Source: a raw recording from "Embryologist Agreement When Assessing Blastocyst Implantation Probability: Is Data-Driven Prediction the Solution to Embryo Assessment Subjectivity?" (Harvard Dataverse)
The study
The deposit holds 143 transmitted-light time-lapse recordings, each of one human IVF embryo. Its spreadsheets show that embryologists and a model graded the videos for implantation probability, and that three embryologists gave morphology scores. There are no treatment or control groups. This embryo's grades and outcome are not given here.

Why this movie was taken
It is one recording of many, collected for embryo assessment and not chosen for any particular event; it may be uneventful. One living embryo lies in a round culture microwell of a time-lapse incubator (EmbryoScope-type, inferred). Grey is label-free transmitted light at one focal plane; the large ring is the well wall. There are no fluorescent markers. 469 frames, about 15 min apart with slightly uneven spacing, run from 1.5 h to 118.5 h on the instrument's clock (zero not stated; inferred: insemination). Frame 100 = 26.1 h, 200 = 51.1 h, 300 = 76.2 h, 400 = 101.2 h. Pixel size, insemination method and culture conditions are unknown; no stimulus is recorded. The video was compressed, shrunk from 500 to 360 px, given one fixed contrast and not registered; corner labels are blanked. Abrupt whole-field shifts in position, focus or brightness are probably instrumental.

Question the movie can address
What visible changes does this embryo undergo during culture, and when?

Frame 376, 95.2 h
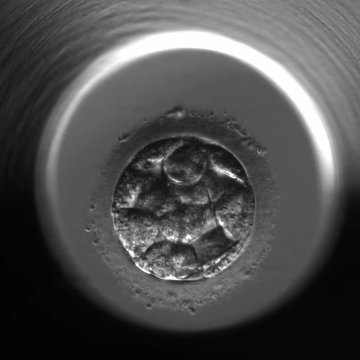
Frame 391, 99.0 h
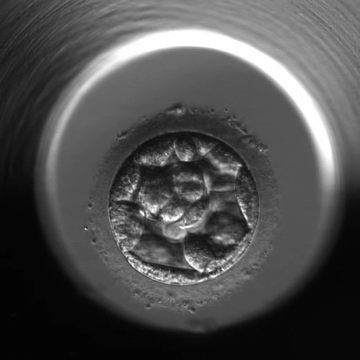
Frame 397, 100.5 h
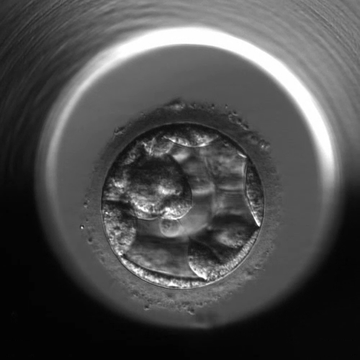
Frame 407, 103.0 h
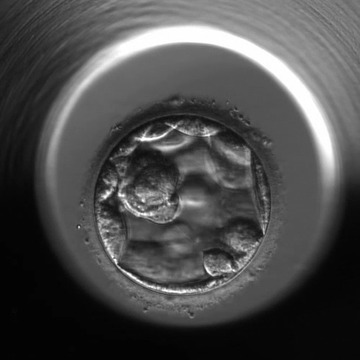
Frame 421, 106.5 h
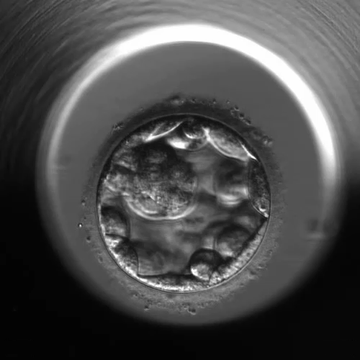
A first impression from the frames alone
A round vesicle sits where the inner cell mass end of a taut strand appears about an hour later. Seen: a smooth, ring-like body lies against the cluster at 99.0–100.5 h, with the tip of the cone-shaped wall cell pointing toward it. By 101.0 h it is gone, and by 101.8 h a straight strand runs from almost the same part of the cluster to that cell. The notes treated the vesicle (bleb or fragment) and the strand (old contact) as unrelated. Inference: expansion may have drawn out a vesicle-bearing bridge into a strand, or the bleb may have been the swollen foot of a strand already present out of focus. The earlier notes cite vesicles moving along such strings in human blastocysts, but this would be a possible origin rather than transport along a mature string. One focal plane leaves chance overlap possible.

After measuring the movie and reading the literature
Clear bubble at the foot of a string
In one human embryo filling with fluid, a clear round body sat for about two and a half hours where the inner cell cluster was parting from a wall cell, and as it went from view a thin string joined those same two places; whether the two are connected could not be shown.

The test that would settle a link between vesicle and string, viewing other focal planes, could not be run. The claim rests on one event in one embryo, with a partial likeness in one of three others.

When the human blastocyst cavity opens, the inner cells gather into a cluster and the wall cells move away. Some stay joined to it by thin cytoplasmic strings. In frames 378-386 of this movie, material still spans the gap between cluster and one wall cell. In frames 388-389 a clear tapered body on the cluster points at that cell's tip; by frame 391 it is a rounder ring, last sharp in frame 397 at 100.5 h.

The first reader saw the string about an hour after the vesicle. The pixels say otherwise. A line is detected beside the vesicle in frame 397 and through frame 404, beyond nearly all control lines given the same freedom of placement; it was not detected in frames 391-393, 395 or 396. The vesicle rim lies close by in frame 397, so that frame is the least secure, but by frame 398 the ring has gone and the line is visible in the unfiltered image. The line's cluster end lies at the vesicle's former rim.

Place is therefore confirmed and timing corrected. Coexistence argues against the vesicle being stretched into the string. I favour a contact that thinned to a string, with a bleb near its foot. Membrane continuity, depth and force are untested.

Several results count against a link. A string foot placed at random on the visible cluster outline would lie this near the vesicle 15-24% of the time. In VVEG_1267 the string appears from a different corner than the round body. In RYBC_852 a round body comes and goes with no string seen there. The gap between vesicle and wall cell widened unevenly, and the string shortened after frame 399. The well image steps by 1 px as the vesicle disappears, so loss of focus may explain that. WDJG_842 shows a bleb beside strings, but the strings were already forming.

The nearest paper opened, PMC10366360, reports strings in most human blastocysts, with vesicles moving along them, and proposes that early connections are elongated during blastulation, though growth was not seen. This movie fits that proposal. A large clear body at the string's foot was not found in the passages read; the source article could not be read. Counting string feet against bleb sites across the 143 recordings is the next step.

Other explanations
1. The vesicle itself was drawn out into the string (the first reader's main idea): about 10%. For: same place, disappearance within one interval. Against: line and round vesicle together in frame 397.
2. Chance overlap, possibly at different depths: about 40%. For: one focal plane; 15-24% chance by position; round bodies on all three other clusters, two of them with no string seen starting there. Against: tapered body against the wall cell in 388-389.
3. Loss of focus or rotation explains the disappearance (compatible with any origin): about 40%. For: 1 px field step, vague arc left in 398, changed cluster outline. Against: sharpness nearly unchanged.
4. The string was already complete but out of focus before frame 397 (compatible with the main explanation): about 50%. For: the contact preceded it. Against: nothing direct; not testable in one plane.
5. A new protrusion grew across the cavity: about 10%. For: no line detected in 391-396. Against: material bridged the gap earlier.
6. Compression or display artefact: under 3% for the string (successive frames, fixed contrast).

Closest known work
Nearest: PMC10366360 (opened). Strings in 81.2% of 208 human blastocysts, read in 11 focal planes; vesicle-like structures move along them (Figure 3 caption). The authors could not detect strings growing across the cavity and propose that they form early, probably at compaction, and are elongated by blastulation. Same: a string between cluster and wall cell, consistent with elongation of an early contact. Left as new: one narrowing contact viewed frame by frame, and a clear body about 21 px across at the string's cluster end; not found in the passages read.
PMC9366165 (opened): strings relate to pregnancy and live birth; origin left open, with migration of polar trophectoderm cited. No bleb-at-foot sequence in the passages read.
PMC6912163 (abstract only): vesicles secreted between cells at onset of the mouse cavity; no strings in the abstract.
Ebner 2020, Eastick 2021/2022 and Salas-Vidal & Lomeli 2004 seen only as cited; not read.

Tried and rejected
Automatic oriented-line search near the foot: not specific, swamped by vesicle rim and cluster edge. Ridge contrast without controls: replaced by displaced controls, then by controls with matched endpoint jitter. Circle fits after frame 397: no clean ring, not used as positions. Chance of coincidence: 15% within 10.6 px, 19% within 12, 24% within 14, on a hand-traced outline, so no significance is claimed. Excerpting and processing: no projection or averaging was applied to the movie and every source frame was kept; the source's single plane, 15 min spacing, compression and downsizing could have hidden an earlier string or the vesicle's fate. Local contrast filtering was used for display; the string is also visible in unfiltered frames from 398.

